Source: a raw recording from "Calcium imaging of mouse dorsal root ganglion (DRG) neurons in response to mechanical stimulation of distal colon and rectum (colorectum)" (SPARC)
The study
The authors image mouse dorsal root ganglia (DRG), ex vivo and still connected to the colorectum, to map which sensory neurons respond to mechanical and chemical stimulation of the gut. VGLUT2-Cre drives the calcium sensor GCaMP6f (brighter when calcium rises) in sensory neurons.

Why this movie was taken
It is one of many recordings across ganglia, mice and stimuli. This is an L1 ganglion; the stimulus, read from the file name, is mucosal shear (fluid flow along the colorectal lining). Only a small share of a ganglion's neurons serve the colon. Top: widefield fluorescence, reduced in size. Bottom: same field, aligned, showing each spot's rise over baseline relative to its surroundings (black none, white 7%), lightly smoothed; it hides field-wide changes, and movement, focus shifts or debris can light it up. 175 frames, 0 to 34.8 s, one in 12 of 2100 kept, so brief events can be missed. The record's frame rate and pixel size don't fit this file; stimulus onset and scale are unknown.

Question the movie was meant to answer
Do any neurons in this ganglion change their calcium signal during the shear recording, and if so which, when and for how long?

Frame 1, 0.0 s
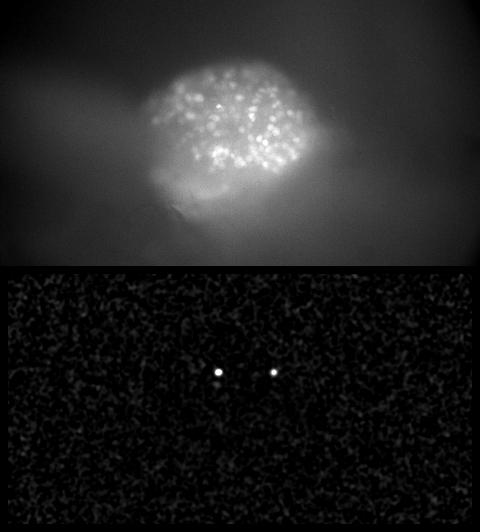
This L1 dorsal root ganglion holds the cell bodies of sensory neurons, each of which sends one axon branch out to a target such as skin, muscle or viscera and another to the spinal cord. The rounded somata crowding the ganglion are VGLUT2-lineage neurons carrying GCaMP6f, but their resting glow reflects sensor content and depth as well as calcium, so a bright cell is not necessarily an active one. In colonic afferents, shear along the mucosa is thought to open mechanically gated channels in the endings. The resulting spikes travel to the ganglion, where those that invade the soma open voltage-gated calcium channels and brighten GCaMP6f. The experiment asks which few neurons do this.

Two neurons already stand above baseline, well apart in the upper half of the ganglion; the one nearer its middle coincides with a conspicuously bright soma. A faint patch beside that cell is too weak to call. The remaining neurons show no local rise, so this is activity in single cells rather than a ganglion-wide change. Both neurons have probably fired recently or are still firing, but with the onset of shear unknown, spontaneous discharge, injury from dissection or an evoked response all remain possible.

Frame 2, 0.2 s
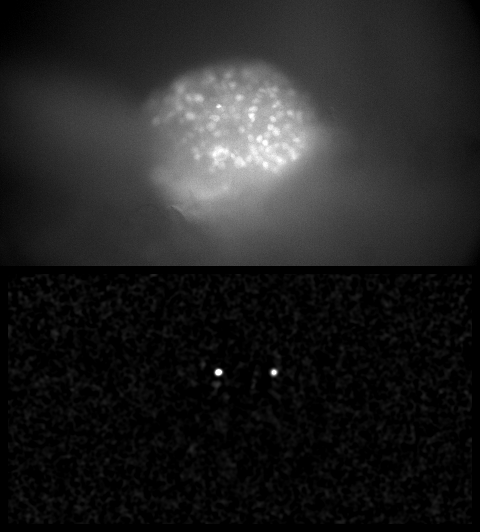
The same two neurons hold their calcium above baseline, and no further cell has clearly joined them. Their persistence makes random camera noise an unlikely source, but it does not show that they are still spiking. In sensory neuron somata, calcium is pumped out and buffered slowly after a burst, and GCaMP6f itself takes a fraction of a second or more to dim, so a steady signal over about 0.2 s fits either continued firing or the tail of earlier firing. Both cells sit at or near the top of the 7% scale, so a modest further rise or fall could go unseen.

The faint patch beside the more central-lying bright soma recurs in the same place, so it is probably not pure noise. It could be a weakly active or deeper neighbour, or slight tissue movement, and it remains too weak to count as a response.

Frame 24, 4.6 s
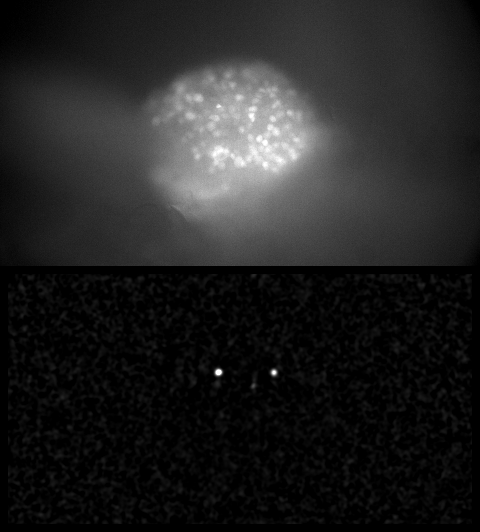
A third neuron is probably beginning to fire while the first two slowly clear calcium. It lies between them, at the lower end of a tight group of bright somata, and its signal has climbed since about 3.4 s. A faint streak beside it fits a slight sideways shift of its bright neighbours, so movement may contribute, but the brightest point sits on one soma.

The two neurons raised at the start remain far above baseline, yet each has lost roughly a sixth of its excess fluorescence over 4.6 s; in the more central cell only the unclipped image shows this, because the map is at its 7% ceiling. The ganglion as a whole dims by less than 1%, so bleaching does not explain it. In this kind of preparation GCaMP6f follows single spikes up to about 4 Hz (PMC6513768), so one brief discharge before the recording would have faded sooner. Thinning spikes could renew calcium entry almost as fast as it is removed, or mitochondria loaded by a strong burst could be releasing calcium slowly.

The faint patch beside the more central neuron has weakened rather than grown. Nothing here marks the onset of shear.

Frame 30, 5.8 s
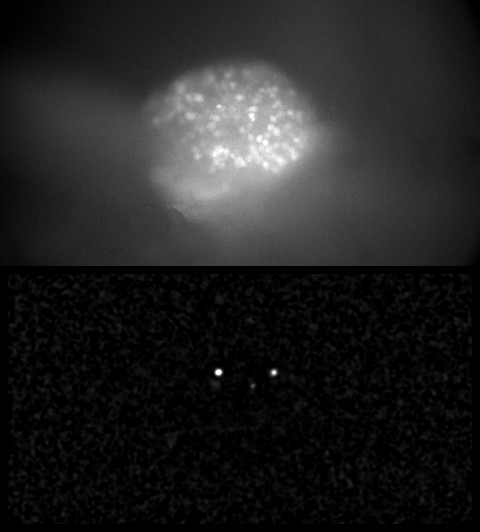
The third neuron reaches the top of a small calcium rise, probably from a short run of spikes. Its signal is highest between about 5.0 and 5.6 s, roughly 5% above its resting fluorescence, and has tightened onto a single soma as the streak beside it disappeared. Sixty-odd other somata change by less than 1% over the same seconds, so a shift of the whole tissue would not produce it, though slight local movement may have shaped the early streak.

The neuron nearer the ganglion's edge holds level until about 5.2 s and then begins to slip, so calcium removal is starting to exceed entry there. The more central neuron stays at the map's ceiling, but its unclipped fluorescence also sags a little, so it is not firing harder. The faint patch below it remains diffuse and unconvincing.

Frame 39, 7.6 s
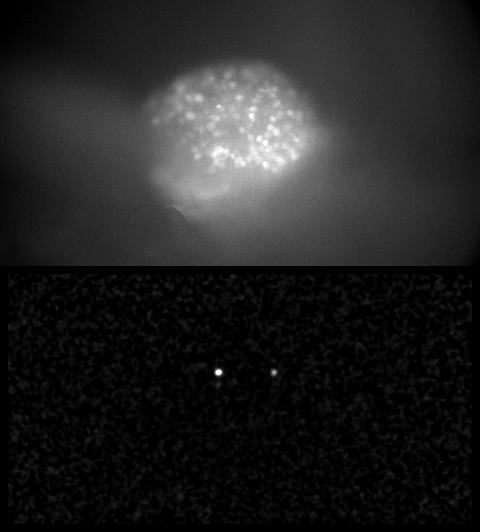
The neuron nearer the ganglion's edge is now recovering: its calcium signal falls steadily from just before 6 s to about two-thirds of its 5.8 s level by 7.6 s, while staying in place. It has probably stopped firing or slowed, so that membrane pumps, exchangers and internal stores now remove calcium faster than it enters. GCaMP6f itself dims within about a second of a calcium drop, so a fall this gradual probably reflects slow clearance from the soma, or sparse continuing spikes. Other somata keep their brightness, so a focus change is unlikely.

The more central neuron does not decline with it. The map is clipped there, but the soma's unclipped fluorescence also holds roughly level, so the two cells differ in firing or calcium load. The third neuron, between them, clears its small rise by about 7 s, within 2 s of its peak, as expected after few spikes.

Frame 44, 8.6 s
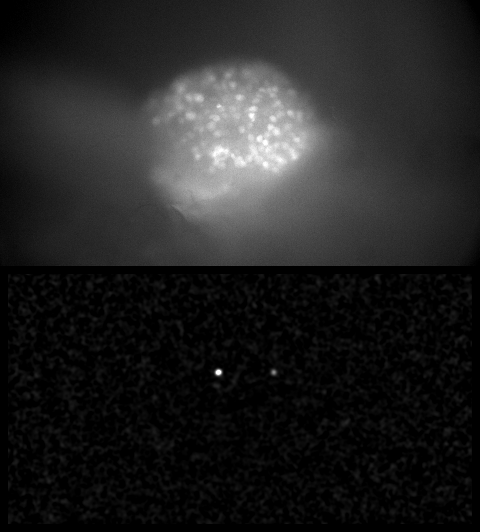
The neuron nearer the ganglion's edge goes on clearing calcium at much the same pace, losing roughly another quarter of its signal between 7.6 and 8.6 s. The even decline gives no sign yet of a slow tail or of a fresh burst. Removal by pumps, exchangers and stores steadily exceeds whatever calcium still enters, though sparse spikes could be stretching the fall.

The more central neuron probably begins its own fast recovery near the end of this interval. The map still shows it at the ceiling, but its unclipped fluorescence, level since about 6 s, turns downward from about 8.2 s. It therefore lags its neighbour by only 2 to 3 s. The faint patch below it persists without growing, and the third neuron stays at baseline.

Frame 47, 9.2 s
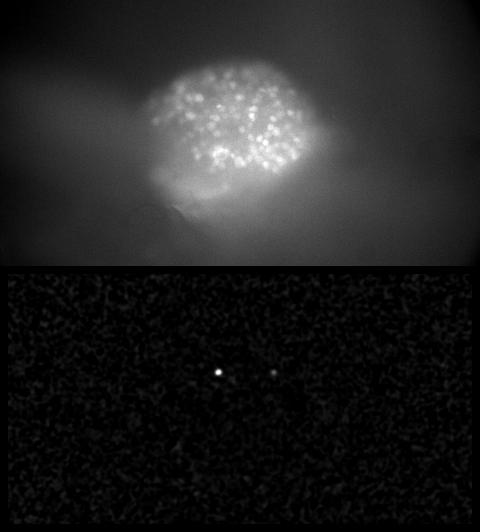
Both of the neurons raised at the start are now clearing calcium together. The one nearer the ganglion's edge drops to a clearly weaker glow by 9.2 s with no fresh rise, more than 3 s after its decline began. The more central one still looks almost saturated in the map, but its saturated core is shrinking and its unclipped fluorescence has fallen by about a fifth since 8.2 s, so calcium removal has overtaken entry there too. Spiking has probably stopped or thinned in both.

The staggered start suggests that they stopped firing at different moments rather than that the tissue moved. The faint patch below the central neuron has sunk almost into the background, which gives no support for a sustained response in a neighbouring neuron, and no new cell has clearly joined.

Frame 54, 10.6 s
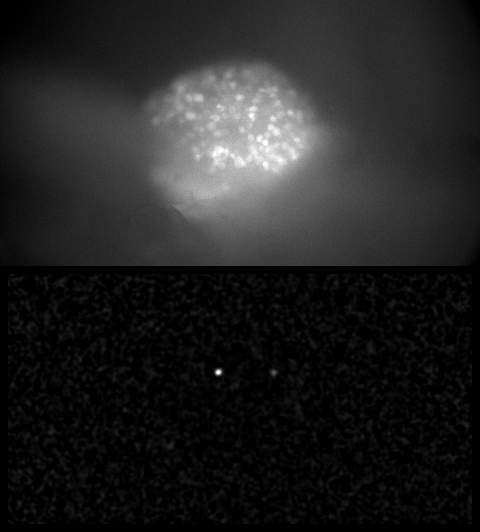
Both recovering neurons take in a little new calcium at the same moment. Each falls until about 10.2 s and then rises again by 10.6 s: the more central cell from a visibly smaller saturated core to a larger one, the cell nearer the edge from a weak glow back to roughly its 9.2 s level. Other somata stay flat and the ganglion does not shift or lose focus, so new spikes reopening calcium channels are the likeliest cause; mitochondrial release alone would not readily turn a fall into a rise within half a second.

The coincidence could mean that a common input, such as a change in flow or muscle tension at the gut, reached both endings, but two cells and a single event make chance a real alternative. Before the rebound, the more central neuron had already lost about two-fifths of the excess it held near 8 s. The faint patch below it is no longer distinguishable, and no new cell has joined.

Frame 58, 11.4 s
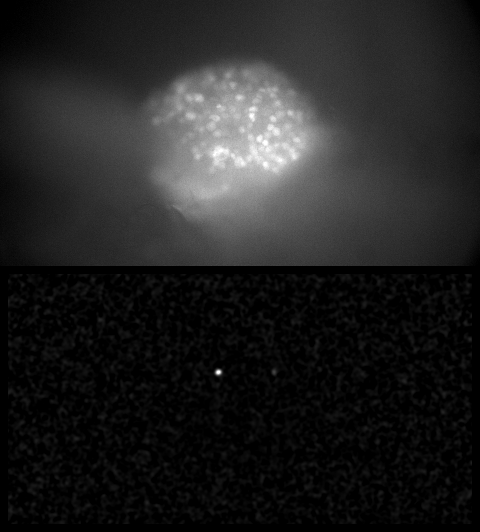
The brief calcium entry is over, and both neurons resume recovery. Each peaks near 10.8 s and then declines: by 11.4 s the one nearer the ganglion's edge has sunk to about two-thirds of that small peak, and the more central one has lost about a tenth of its own, although its core still touches the display ceiling. A rise lasting under a second followed by an immediate fall fits a few spikes, after which pumps and exchangers again outpace entry.

Between such interruptions both cells lose calcium with a time constant of roughly two to four seconds, longer than GCaMP6f's own switching-off, so cytosolic calcium itself is probably falling slowly. Gradual mitochondrial release or thinning, sparse spikes could stretch the decline this way. No new neuron has joined.

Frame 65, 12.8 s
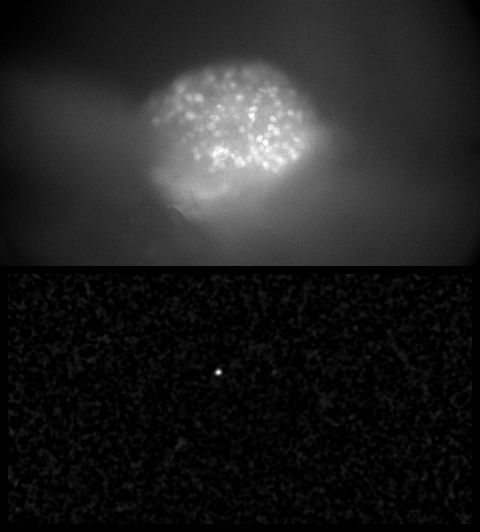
The more central neuron probably fires again during this interval. Its calcium signal drops below the display ceiling by about 12.0 s, stays lower at 12.4 s, then climbs back by 12.8 s to a smaller saturated core than at 11.4 s. A rise after a fall, while other somata stay flat, is easier to explain by new spikes reopening voltage-gated calcium channels than by slow mitochondrial release alone. Like the rebound near 10.8 s it only interrupts a longer recovery, and it starts from a lower level.

The neuron nearer the ganglion's edge shows no matching rebound this time and fades to a trace only slightly above background, so the two cells do not always receive input together. Pumps and exchangers have probably brought its calcium close to baseline. A diffuse patch in the pale tissue below the crowded somata is not soma-shaped, so it more likely reflects slight movement than another responding neuron.

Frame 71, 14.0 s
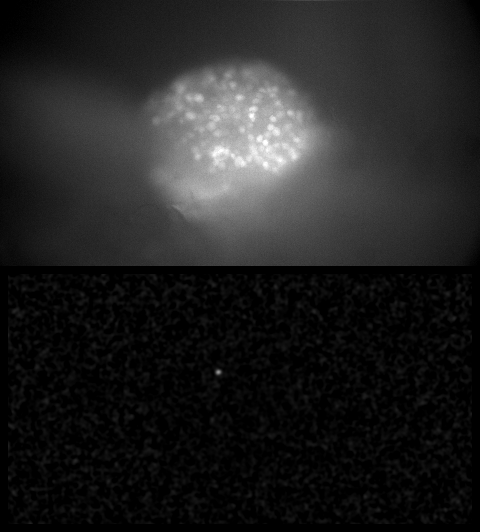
The more central neuron resumes its recovery after the last brief rebound: its calcium signal falls step by step from the display ceiling at 12.8 s to a little over half the scale by 14.0 s, without moving or rebounding. The cell has probably stopped firing or slowed sharply, so pumps, exchangers and mitochondria now remove calcium faster than it enters. The 12.8 s rebound, if it was firing, was therefore perhaps a last few spikes. This is the end of a fall that began near 8 s, only 2 to 3 s after the neighbour's, and that two short rebounds prolonged.

The neuron nearer the ganglion's edge loses its last clear trace by about 14.0 s, placing its calcium near baseline. The diffuse patch in the pale tissue also disappears, which fits brief movement, and no new neuron has joined.

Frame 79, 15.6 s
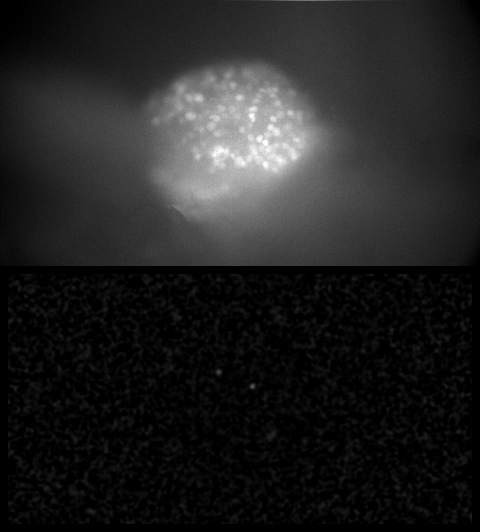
The third neuron starts firing again while the more central one keeps recovering. It is the same soma that brightened briefly near 5 s, and its calcium had returned to baseline in between. It is barely hinted at 14.6 s, distinct by 14.8 s, and stronger by 15.6 s, when it outshines the fading cell. GCaMP6f can rise within about a tenth of a second of a spike, so a climb over roughly a second suggests repeated spikes whose calcium entries add up. With shear timing unknown it cannot be called evoked, but recurrence in one cell favours neuronal activity over a tissue shift.

The more central neuron falls from over half to about a quarter of the scale without rebounding, so calcium removal still exceeds entry. A faint patch among the lower somata appears late and is broader than the responding cells; it could be slight movement or an out-of-focus neuron.

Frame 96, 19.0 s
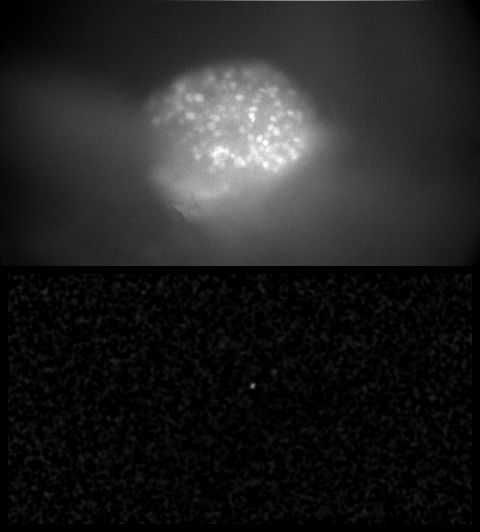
The third neuron sustains its second discharge for more than 4 s, and the neuron nearer the ganglion's edge begins to raise calcium again. The third cell climbs to a peak near 18.4 s, still below the display ceiling, and stays high at 19.0 s. A slow climb over seconds, rather than a jump and decay, fits repeated spikes whose calcium entry outpaces removal. Equally bright somata nearby stay dark, making a tissue shift a weaker explanation. The faint spot that appears at about 18.6 s lies exactly on the edge neuron, which had been near baseline since about 14 s, so a few new spikes are likely there.

The more central neuron fades to near background by about 17.8 s. Outside its rebounds it cleared calcium with a time constant of about 2 to 4 s, much like the edge neuron, so the two may differ mainly in when firing ended.

The patch among the lower somata stays in place, strongest near 16.6 s, and fades out by 19.0 s. Its smooth rise and fall and its breadth, about twice that of the responding somata, make a weak transient in a deeper, out-of-focus neuron plausible.

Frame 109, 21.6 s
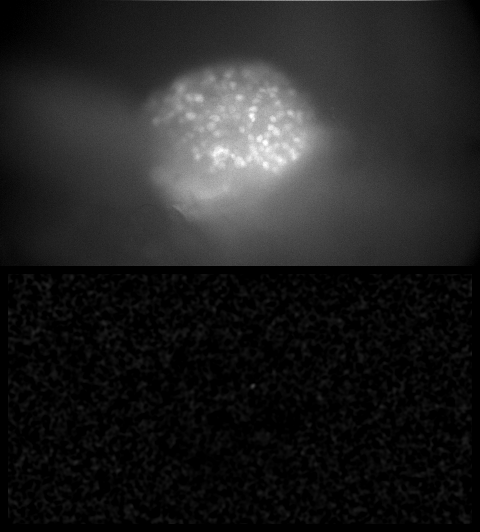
The neuron nearer the ganglion's edge fires weakly a second time while the third neuron passes its peak. The edge cell's faint signal dips at 19.4 s, returns as a compact spot by 19.8 s, peaks near 20.2 s at roughly a quarter of the level it held at the start, and has fallen by more than half at 21.6 s. It brightens on the same soma as before while other cells stay flat, so renewed spiking with a small calcium load is the likeliest cause. Its return shows that this cell was not simply decaying from an injury discharge before the recording.

The third neuron stays strong until about 20.8 s, then weakens by 21.2 s and is a small, dim spot by 21.6 s, so it has probably stopped firing or slowed after roughly 6 s of raised calcium. The two cells fade within the same second. That could reflect the end of a shared input or chance; a common focus shift is less likely because neighbouring somata do not dim. No other neuron has clearly joined.

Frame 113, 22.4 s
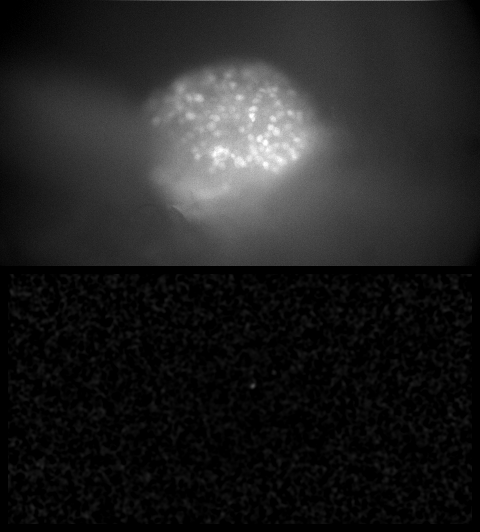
The third neuron stops recovering and probably takes in a little more calcium. Its signal bottoms out near 22.0 s and is about half as strong again by 22.4 s on the same soma, a small rise, but larger than other somata show. After the quicker drop before 21.6 s, entry now matches or slightly exceeds removal. One or a few spikes could do this; mitochondria returning stored calcium to the cytosol would more readily flatten a decline than reverse it.

The neuron nearer the ganglion's edge keeps a faint trace of its second rise, level from 21.6 to 22.4 s and barely above the background grain, so it has not quite cleared its calcium. The more central neuron stays at background, and no additional neuron can be said to have joined.

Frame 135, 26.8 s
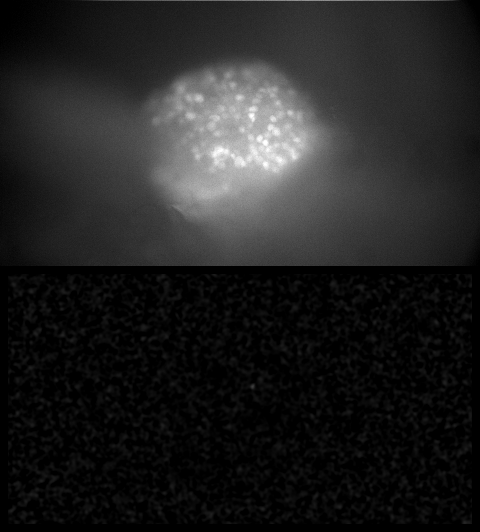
The third neuron nearly completes its recovery, then takes in calcium again in a short separate rise. Its spot persists to about 23.2 s, fades at 23.8 s and is almost lost in the background by 24.6 s. It reappears on the same soma by 25.2 s, peaks near 25.5 s at about three-fifths of its 18.4 s peak, sinks close to background again by 26.6 s and is just returning at 26.8 s. A quick rise and decay within about 1.5 s is what a few spikes would leave, and passive mitochondrial release would not readily explain it. Other somata stay flat, so a shift of the tissue is unlikely.

The neuron nearer the ganglion's edge clears the last of its second rise by about 24.4 s. The more central neuron stays at background, and no other neuron has joined.

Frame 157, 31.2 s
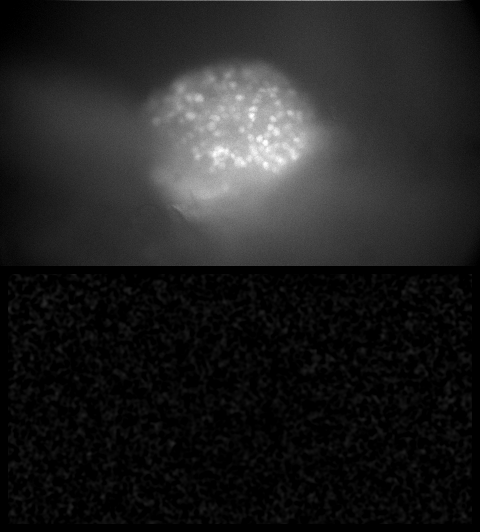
The third neuron fires again, clearly this time, then clears the calcium and returns to baseline. Its faint signal of 26.8 s grows on the same soma to a peak near 27.8 s, weakens by 29.0 s and is lost in the background soon after 30 s. The rise builds over several frames while equally bright somata nearby stay dark, so added spikes explain it better than a tiny shift of the tissue. Its peak is almost as high as that of the long discharge near 18.4 s, but it is much shorter, as expected if spikes came at a similar rate for less time. With the smaller rise near 25.5 s, the cell now looks intermittently active rather than driven once.

A faint glimmer on the more central neuron at about 28.6 s has an equally faint spot beside it, so slight local movement could explain it. By 31.2 s all three responders sit at background and no other neuron has joined. Without the shear timing, the repeated firing could be evoked or spontaneous.

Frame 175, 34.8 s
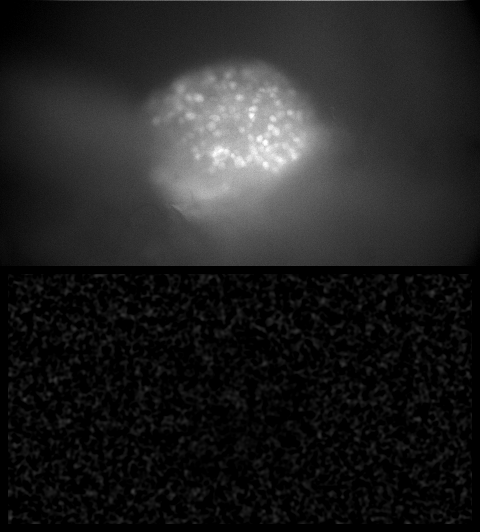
The ganglion is almost quiet to the end of the recording: the third and edge neurons do not rise again, and no new neuron joins. The more central neuron shows a faint return from about 32.6 to 34.2 s, on the same soma but only about a twentieth of its starting level; a spike or two could produce it, and I would not count it firmly. The third neuron's fluorescence sinks slightly below its level of 8 to 14 s, so either its calcium was not fully at rest then or the soma has slipped a little in focus. The grain strengthens at 34.8 s equally outside the ganglion, so it is camera noise rather than many neurons firing weakly.

The movie therefore shows three neurons with convincing calcium changes, two of them repeatedly active. The edge neuron recovers from its starting rise by about 14 s and returns weakly from about 18.6 to 24 s. The more central one recovers by about 17.8 s. The third rises briefly near 5 s, strongly from about 14.6 to 21 s, and again near 25.5 and 27.8 s. Their partly staggered timing fits independent discharge, but afferents with different thresholds or adaptation rates could also respond this way to shear. Without the stimulus timing, none can be identified as a shear-sensitive colonic afferent.

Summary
In this L1 ganglion, spikes that invade a sensory neuron's soma open voltage-gated calcium channels and brighten GCaMP6f. Pumps, exchangers and mitochondria then clear the calcium. Three separate neurons showed convincing changes, two of them more than once, while most others stayed flat.

Two were already raised at 0 s and sagged slowly at first. The one nearer the ganglion's edge began its main fall just before 6 s and was near baseline by about 14 s. The more central one began to fall near 8 s, which clipping of the map hides, and reached background by about 17.8 s. Both rebounded briefly at 10.2–10.8 s, and the central one again at 12.2–12.8 s, probably from new spikes. The central soma is conspicuously bright in the raw image early on and blends with its neighbours later, so much of that brightness was calcium. The edge neuron returned weakly at about 18.6–24 s.

The third, between and below them, rose briefly near 5 s and cleared by about 7 s. It rose again from about 14.6 s, peaked near 18.4 s and fell after 20.8 s. Two shorter rises followed, near 25.5 and 27.8 s, and it was at baseline soon after 30 s.

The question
The movie answers this partly. Three neurons change their calcium signal. The edge neuron is raised from the start to about 14 s (0.0, 7.6 and 12.8 s frames) and weakly from about 18.6 to 24 s (19.0 and 20.8 s frames). The more central one is raised from the start to about 17.8 s, with a doubtful faint return near 33 s. The first onsets of both are missed, so those durations are unknown. The third is active at about 3.4–7 s, 14.6–24.6 s, 25–26.4 s and 26.8–30 s (5.8, 19.0, 25.8 and 27.8 s frames). At 34.8 s none is raised. A broad, faint patch among the lower somata at about 15.4–18.6 s may be a deeper neuron. Brief or very weak responders could have been missed, and the seconds depend on an uncertain frame rate. Without the shear timing, the movie cannot show whether any change was evoked.

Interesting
1. The first two neurons took roughly 8–10 s to recover, with time constants of about 2–4 s between rebounds, longer than GCaMP6f's own decay. This could reflect slow mitochondrial calcium release or thinning spikes; the rebounds favour some continued firing. The slow fall is fairly certain, its cause is not. Recording spikes while imaging, then blocking mitochondrial uptake, would separate them.

2. The third neuron fired in at least four episodes of unequal length. In other work, mucosal colonic afferents are mostly silent at rest and give brief bursts to light stroking (PMC6288476), so repeated episodes could follow changes in flow, or could be spontaneous discharge in a cell that does not serve the colon. Confidence in any link is low. Repeated shear trials with logged onset, no-flow controls and retrograde labelling from the colon would test it.

3. Some changes coincide: the first two neurons rebounded together near 10.8 s, and the edge and third neurons both faded near 21 s. Other somata stayed flat, so a field-wide shift is unlikely. A shared input, coupling through satellite glia or chance remain possible, and confidence is low. Counting coincidences over many trials, and repeating with gap-junction blockers, would test this.

